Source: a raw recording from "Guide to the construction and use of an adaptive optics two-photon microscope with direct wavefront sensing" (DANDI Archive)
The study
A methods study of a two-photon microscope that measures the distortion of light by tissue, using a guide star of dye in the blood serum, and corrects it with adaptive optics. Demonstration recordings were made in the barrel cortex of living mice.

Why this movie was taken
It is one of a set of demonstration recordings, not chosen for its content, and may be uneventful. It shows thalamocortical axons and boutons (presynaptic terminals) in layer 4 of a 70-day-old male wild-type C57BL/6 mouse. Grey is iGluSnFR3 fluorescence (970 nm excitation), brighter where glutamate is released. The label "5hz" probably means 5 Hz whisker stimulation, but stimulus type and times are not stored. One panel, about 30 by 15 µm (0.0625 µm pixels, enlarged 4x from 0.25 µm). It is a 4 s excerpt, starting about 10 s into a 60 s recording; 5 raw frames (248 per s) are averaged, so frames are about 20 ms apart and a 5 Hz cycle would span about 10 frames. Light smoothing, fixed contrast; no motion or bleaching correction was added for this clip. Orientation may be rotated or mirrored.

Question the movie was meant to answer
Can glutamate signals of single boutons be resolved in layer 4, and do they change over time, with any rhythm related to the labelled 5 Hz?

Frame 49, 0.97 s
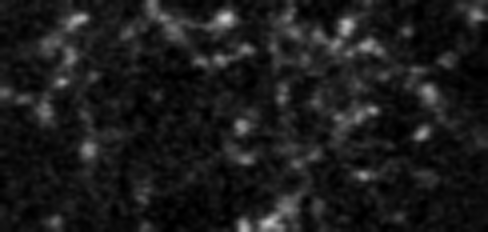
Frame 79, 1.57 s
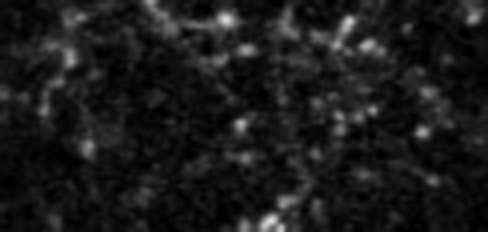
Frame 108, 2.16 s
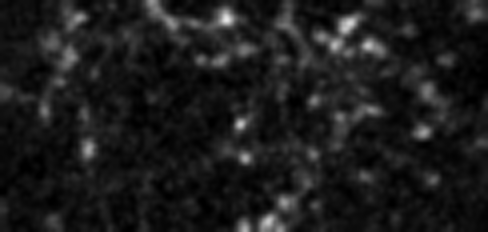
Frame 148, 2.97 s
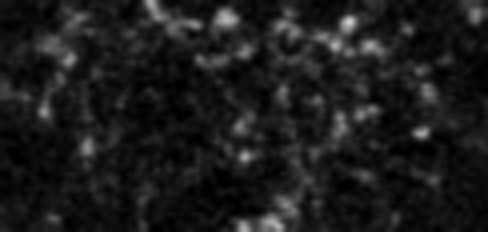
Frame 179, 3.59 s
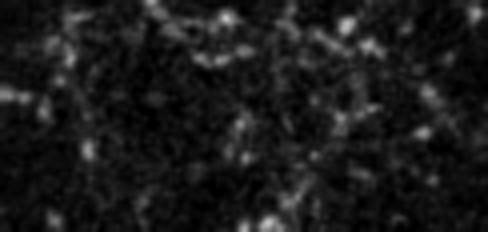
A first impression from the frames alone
A distant set of boutons co-releases off the beat, and two of its members repeat. Seen: at 1.67-1.69 s three boutons many micrometres apart are bright while most rhythmic boutons are low. At 2.26 s the thick-shaft and above-cluster boutons flare again, now with the isolated right-hand bouton. The notes record slow fades of about 100 ms. Inference: this is a functional fingerprint of one axon, or of a few axons sharing input, within a field of intermixed fibres. The changing third member could reflect release failure in one case and chance or shared input in the other. Two events cannot separate these.

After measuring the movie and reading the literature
Two unpaced boutons fire together off the beat
In a patch of mouse whisker cortex where most nerve terminals release glutamate five times a second, two terminals 12.6 micrometres apart hardly follow that rhythm and instead released together in both of the two off-beat bouts seen in four seconds, with a third joining clearly in one, most simply because they belong to one nerve fibre.

First, what is missing: 'one axon' needs a z-stack, spikes from the parent cell and the full 60 s recording, and none was available. What follows rests on two bouts in one field.

Most boutons here release glutamate at 5.0 Hz, in step with the labelled stimulus. Three hardly do: the bouton on the thick shaft, the one above the bottom cluster and the end bouton of the short right-hand row (beat dF/F 0.03-0.04, against 1.21 in a strongly driven bouton). At frame 84, about 40 ms before a beat peak, these are the only 3 of 60 sites to brighten. At frames 113-116 the shaft and above-cluster boutons brighten again, so that pair shares 2 of 2 bouts. Registration and the median site are unchanged.

The first reader's third member needs correcting. The row bouton is clear in bout 1 only; a weak rise at 115-116 is not significant on its own. The isolated right-hand bouton is a beat-follower, and several other sites, some along its apparent fibre, join it at 115. Bout 2 is therefore better read as the unpaced pair plus a driven fibre.

The pair has the highest correlation of 1770 pairs (0.86, next 0.67), with p about 0.0005 after allowing for selection, and each bout alone exceeds the 99th percentile. Their time courses match within noise in both bouts. Against this, they are uncorrelated outside the bouts in raw traces, no linking fibre is seen, and the dip at frame 114 is clear in only one of them. I put one axon at 65% and separate axons with shared input, such as whisker movement, at 30%; the driven fibre starting in the same frame keeps that rival alive.

Mechanism is untested. Bout 1 decays slowly (77 and 82 ms; 0 of 183 driven responses do), which suggests several spikes, but bout 2 does not (25-44 ms).

Could the processing have produced it? Averaging to 20 ms hides spike order and could make separate spikes look simultaneous, but cannot light distant sites together. Clipping at the display maximum may lengthen the bout 1 decays; driven boutons reach similar brightness. A single plane hides connecting fibres, and the 4 s excerpt limits the count to two.

The other movie cannot test this, and the source paper was not found. The nearest paper I opened, PMC10250197, images paced layer 4 boutons and, in visual cortex, three boutons with their parent cell's spikes, including putative failures. What is left as new is one clean example, not a new phenomenon.

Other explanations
1. Two or three different thalamic axons with shared input, such as self-generated whisker movement or a thalamic state change (about 30%). For: in bout 2 beat-following #5 starts in the same frame, 113, and other driven sites join at 115; the dip is unequal in #11 and #8. Against: frame 84 of bout 1 recruits only 3 of 60 sites, and the #11 and #8 time courses match within noise.
2. Chance coincidence of unrelated sparse boutons (about 2%). For: only two events. Against: p about 0.0005 after allowing for pair selection, and each bout alone beyond the 99th percentile.
3. Motion, focus or display artefact (<2%). Against: stable registration, other sites unchanged, bouton-sized spots lasting several frames.
4. Mistimed responses to the 5 Hz stimulus (about 3%). For: both bouts start 2-3 frames before a beat peak. Against: little or no response at the other beats. Stimulus times are not stored, so this stays untested.
5. Spillover from one site: excluded by 8-13 um separation with no signal between.

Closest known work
Nearest opened: PMC10250197 (passages and one long section). Same: iGluSnFR3 in VPM axons in layer 4 with adaptive optics, about 250 Hz, air-puff stimulation including 5 Hz; 123 boutons showed no time-lag differences. It also recorded three neighbouring boutons (Fig. 5f) during cell-attached recording of the parent cell, marking putative release failures. Differs: that ground truth is in sparse visual-cortex axons, and the passages read describe no off-beat sets in layer 4. Left as new: one example of unpaced boutons sharing off-beat bouts inside a field of paced ones.
PMC12121936 (opened, passages). Same: groups separate axon ROIs as one neuron from correlated activity, including ROIs far apart in the field (r above 0.7-0.8). Differs: calcium, hippocampus, many events instead of two.
PMC9206079 (abstract only). Same: glutamate release at many outputs of one axon, varying among synapses. Differs: single imaged pyramidal cells and synchronous versus asynchronous release.
PMC12488484 (abstract opening only). Boutons on the same branch can differ in activity. Differs: corticostriatal axons, motor learning.
PMC5974322 and PMC6335263 (abstracts only). Calcium imaging of thalamocortical synapses or boutons; differ in signal and speed.

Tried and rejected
Motion and focus artefact: registration and site-wide brightness unchanged. Shared dip at frame 114 as proof of one spike train: significant in #11 (5.4 sigma) but not in #8 (1.6). Burst reading for both bouts: only bout 1 is slower than driven responses. #24 as a member in both bouts: not significant in bout 2 alone. Correlation outside the bouts: none in raw traces; a residual r of 0.46-0.53 vanished (0.03-0.10) once the frame-common signal was subtracted. Lit fibre linking the trio: combined bout map shows spots only. Fibre of #5 as one axon by residual correlation outside the bouts: 0.03-0.32, one of four above the null 95th percentile of 0.24. Neighbour bleed into #8: beat response stays small at 3 px radius. Searches on thalamic bursts and on bouton grouping gave no closer match.

